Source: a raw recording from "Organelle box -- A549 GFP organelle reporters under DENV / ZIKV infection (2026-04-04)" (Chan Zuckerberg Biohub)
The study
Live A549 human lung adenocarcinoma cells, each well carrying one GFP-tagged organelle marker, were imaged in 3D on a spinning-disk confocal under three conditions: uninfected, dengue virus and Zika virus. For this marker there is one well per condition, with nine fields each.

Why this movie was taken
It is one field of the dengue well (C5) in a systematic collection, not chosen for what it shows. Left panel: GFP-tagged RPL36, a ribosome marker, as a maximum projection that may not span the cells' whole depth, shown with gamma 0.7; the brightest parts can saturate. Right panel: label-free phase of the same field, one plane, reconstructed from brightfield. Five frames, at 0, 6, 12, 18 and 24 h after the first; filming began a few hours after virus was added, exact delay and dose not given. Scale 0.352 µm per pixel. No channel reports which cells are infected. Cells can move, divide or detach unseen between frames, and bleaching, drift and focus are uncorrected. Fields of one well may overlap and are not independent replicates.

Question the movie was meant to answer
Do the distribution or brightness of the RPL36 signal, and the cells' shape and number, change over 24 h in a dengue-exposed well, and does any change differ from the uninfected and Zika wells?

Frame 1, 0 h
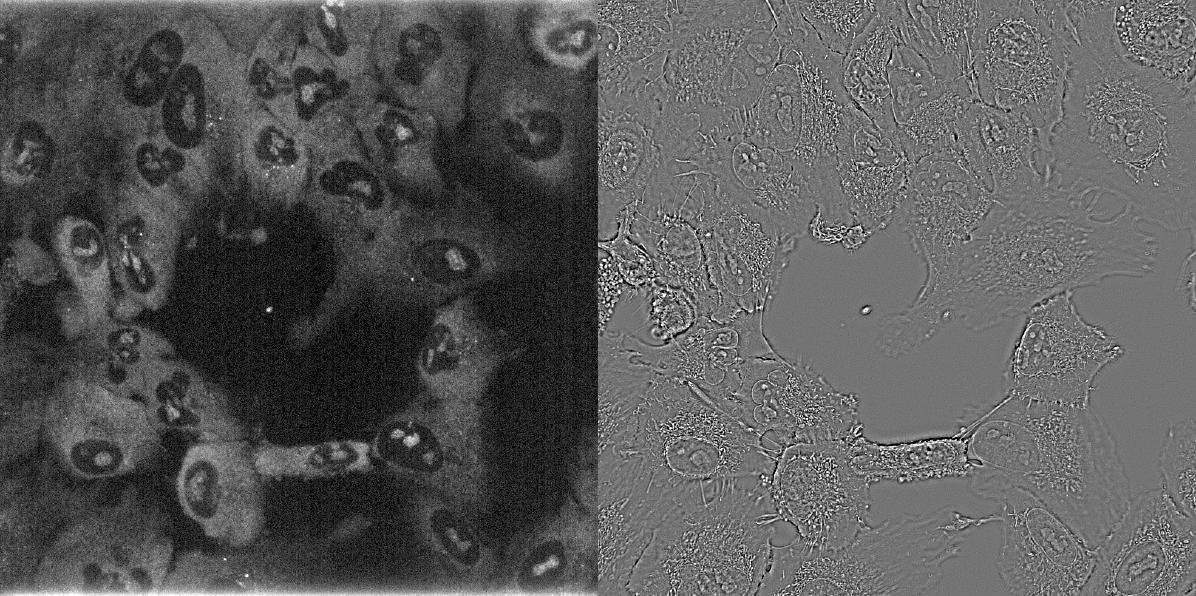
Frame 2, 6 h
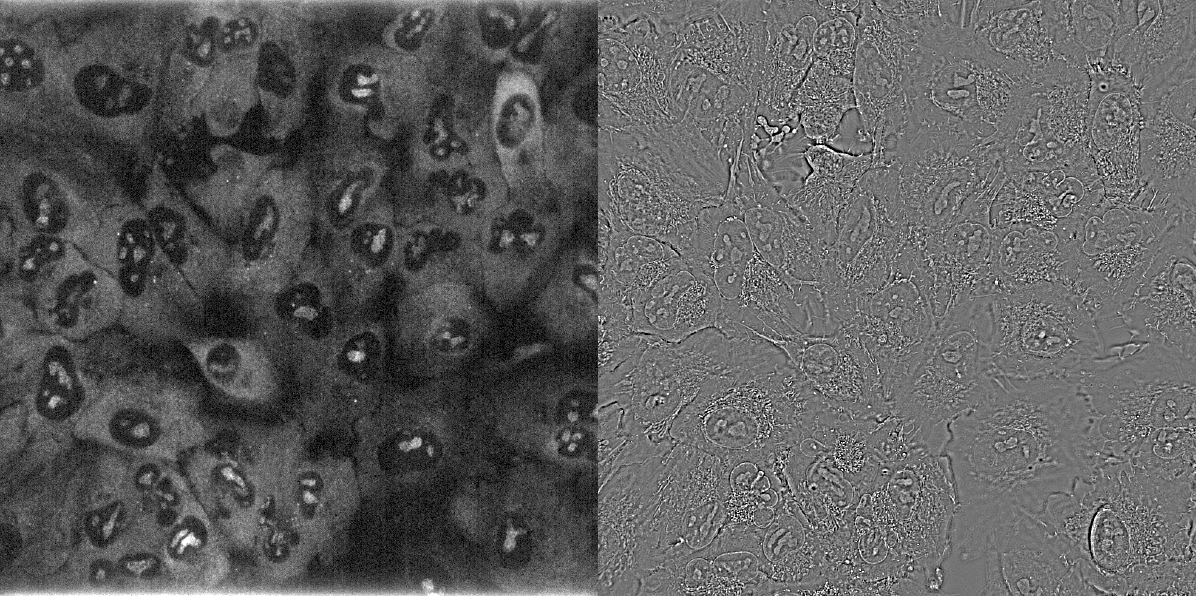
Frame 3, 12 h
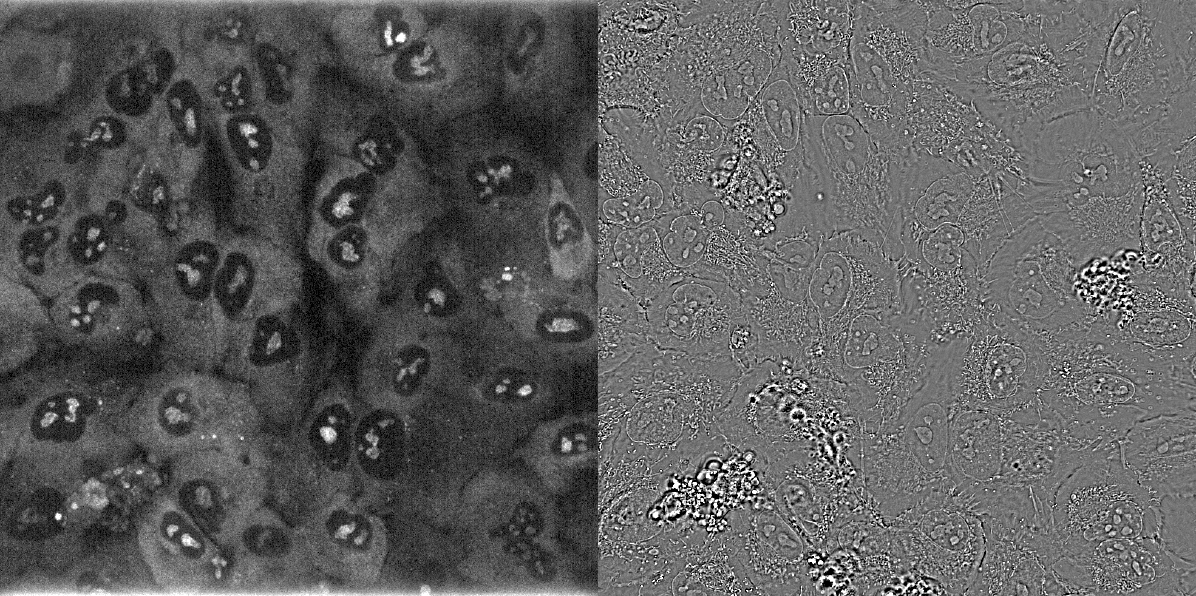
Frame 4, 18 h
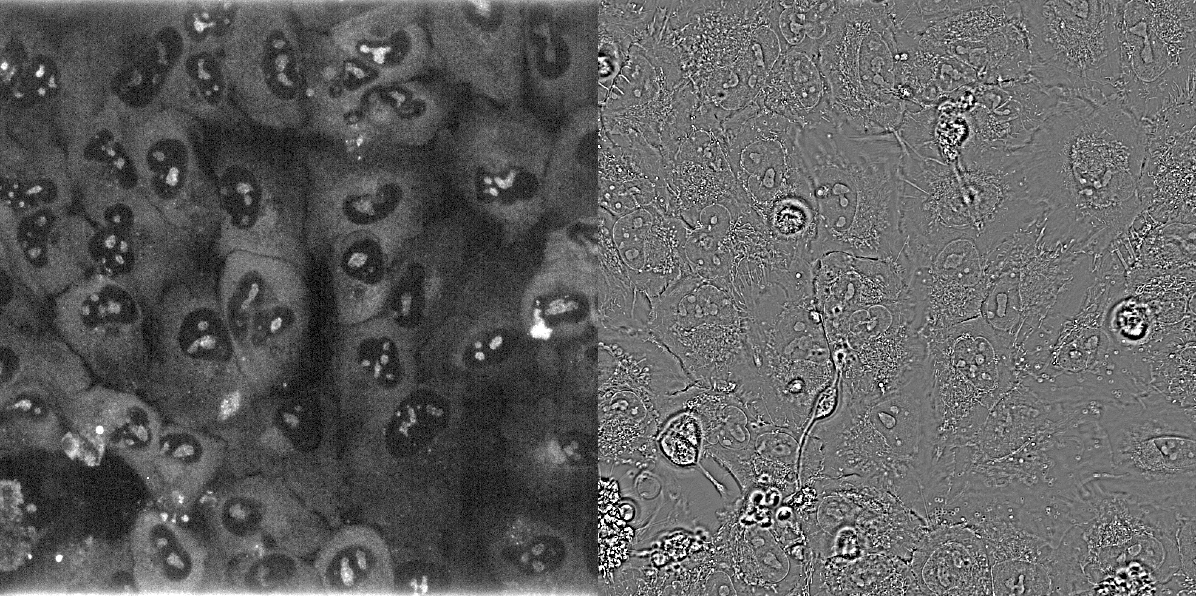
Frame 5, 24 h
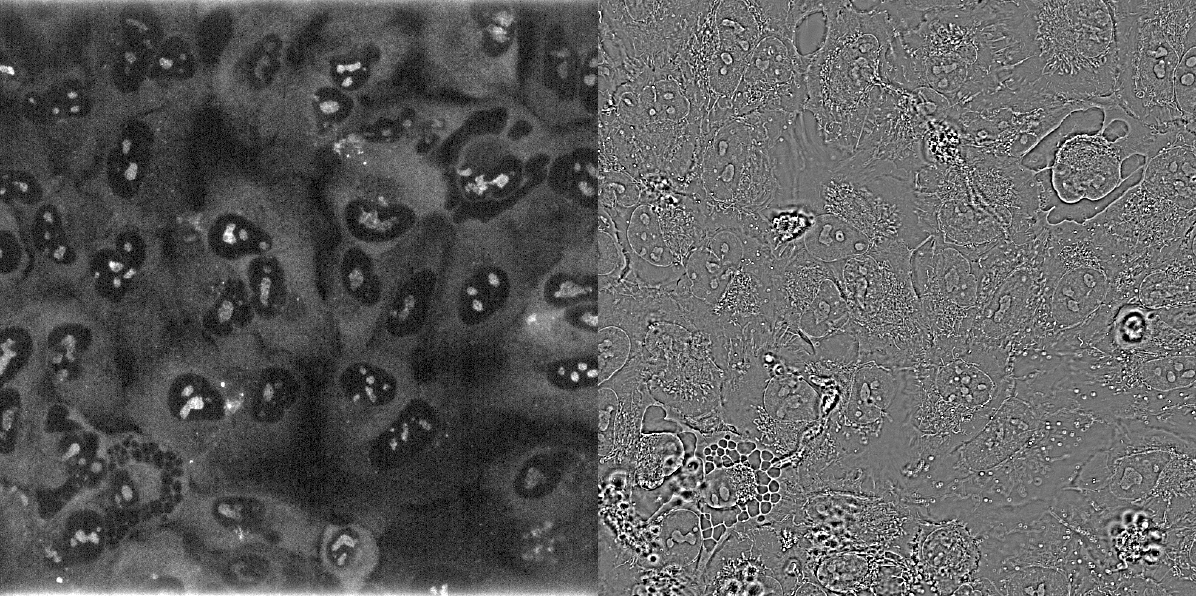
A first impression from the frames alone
Foam-like honeycomb of polygonal, RPL36-excluding vacuoles around an intact nucleus. Seen: the spaces are tightly packed and share thin, fairly straight walls like a foam, in both phase and RPL36, while the nucleus and nucleoli persist. No such cell is evident at 18 h. Inference: close packing without obvious fusion suggests many compartments swelling within a limited cytoplasm. Swollen endosomes or macropinosomes (methuosis-like), swollen ER (paraptosis-like) or engulfed debris could each do this. RPL36 helps: walls of rough ER should keep ribosomes on the face turned to the cytoplasm, whereas endosomal walls need not. The cause, dengue or general stress, is open; a Zika field reportedly shows it too.

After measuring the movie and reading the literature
Foam-filled cells appear late in dengue-exposed well
At 24 hours, 4 of very roughly 100 cells in three fields of a dengue-exposed well, and 1 of about 30 in a Zika-exposed field, had cytoplasm crowded with clear bubbles around a nucleus; none was seen among about 74 cells in two uninfected fields, which is too few to show that the virus is the cause.

What is missing comes first. Nothing here reports infection, compartment identity or depth, and there is one well per condition, so cause and mechanism are untested.

The foam is real. At 24 h one cell in the lower left of this dengue field carries a belt of about 45 polygonal compartments, median 3.5 µm wide, around a nucleus with nucleoli. Walls drawn from phase carry more RPL36 than lumens, by 11.9 or 16.2 grey units depending on the mask, above every shifted control; granular cytoplasm in three uninfected patches shows no such difference. Phase is one plane and GFP a maximum projection. Projection can blur or overlay cells but would not draw walls that match the phase.

The site held a gap, a rounded cell and debris at 18 h, so the cell may have moved in and its onset is unknown.

It repeats in 2 of 5 other movies. DENV_8 has three vacuolated cells and ZIKV_4 one. DENV_4 has none, nor do two uninfected fields. That is 4 of roughly 100 dengue-well cells, 1 of about 30 Zika and 0 of about 74 uninfected, on rough nucleus counts. Three of four fields against none of two gives P = 0.2; pooling cells gives about 0.1. Scoring was unblinded, and automatic detection confused debris with vacuoles.

The best reading is vacuoles inside the cell. Round vacuoles lie among organelles in some cells and pack into polygons in others, a series inferred across cells. An RPL36-bright band outside part of the main foam fits an outer rim of cytoplasm. Against this, lumens are as dark as a nearby cell-free gap, so packed blebs or outside pockets stay possible. The large smooth dark lobes elsewhere should not be counted, since uninfected fields have similar-looking gaps.

The first reader hoped ribosomes on walls would point to rough ER. At 0.352 µm per pixel they cannot, because thin cytoplasm between two endosomes would also glow. ER swelling leads only because Zika vacuoles are reported as ER-derived. Swollen macropinosomes are a serious rival in A549 cells (abstract).

The record reports no result. Zika vacuolization is well known, and dengue vacuolates blood monocytes. I found no report in dengue-infected A549 cells, but the key Zika paper could not be opened. This is at most a new case of a known kind. The decisive next test is blind counting in all nine fields per condition, and in the archive's NCLN and LAMP1 wells.

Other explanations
(1) Swollen macropinosomes or endosomes (methuosis-like), about 30% for origin. For: clear, often peripheral vacuoles; a drug makes K-Ras-mutant A549 cells vacuolate this way (PMC9267113, abstract only). Against: nothing specific. Test needed: fluid-phase tracer or endosome marker; not available. (2) Swollen lysosomes or phagosomes after eating debris, about 15%. For: the main cell touches debris, and dengue fields hold dead-cell debris from 12 h. Against: DENV_4 has debris but no foam cell; lumens look empty. Test needed: LAMP1 wells, not in this session. (3) Packed blebs or extracellular pockets, 10-15% for the main cell. For: sharply outlined compact body, belt at the periphery, lumens as dark as a gap. Against: RPL36 on walls and a bright outer rim. Test needed: z-stack; not available. (4) Stress, crowding or late-culture effect unrelated to virus, about 50%. For: few cells, single wells, no significant difference. Against: none in two uninfected fields that fill in by 24 h. Test needed: all nine fields per condition. (5) Lipid droplets, unlikely: they should be bright in phase, whereas lumens are darker than walls. (6) Imaging artefact, unlikely: phase is a single plane and GFP a maximum projection, made separately, yet both show the belt. Projection can blur walls, add signal from above or below and merge overlapping cells, so it could place a neighbour's cytoplasm over the rim; it would not draw walls matching the phase.

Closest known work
Nearest opened: PMC6971992 (review, passages read), which reports extensive ER-derived vacuoles in Zika-infected cells by time-lapse and electron microscopy, ending in paraptosis-like death, citing Monel et al. Same: many large vacuoles in cytoplasm. Differs: Zika, with the vacuole origin identified. PMC7508361 (passages read): strong vacuolization by EM in Zika-infected human myoblasts at 48 h; other cell type and virus. PMC9555206 (passages read): vacuoles in Zika-infected neural progenitors, more at 72 h; it names HeLa, fibroblasts and astrocytes as the cells in the earlier report. PMC8121593 (passages read): dengue raises vacuolated monocytes in whole blood at 24 h (82.5% against 24.1% mock); blood cells, not epithelium. Monel et al. 2017 (PMC5470047): tried, not in the open collection, so whether it tested dengue or A549 is unchecked. Abstract only: PMC1082913 (huge vacuoles in dengue-exposed monocytes at 1-6 h) and PMC9267113 (drug-induced methuosis in A549). Left as new, if virus-linked: foam-like vacuolization in dengue-exposed A549 cells, with polygonal packing and intact nucleoli.

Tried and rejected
First detector of closed compartments missed most of the visible foam, so its counts mean nothing. A ray-based detector found part of the foam but also fires on dead-cell debris; its 24 h totals (main 49, DENV_4 24, DENV_8 34, ZIKV_4 8, uninfected 0 and 1) mix debris with vacuoles, and DENV_4 scores 24 with no foam cell, so they are not used as vacuolization rates. Automatic nucleus counts miss some nuclei and mark some empty dark areas; they give only the order of the denominators. In ZIKV_4 the vacuoles are not visible by eye as RPL36 holes, though averaging finds a small difference. Using RPL36 walls to tell ER from endosome was rejected at this resolution.

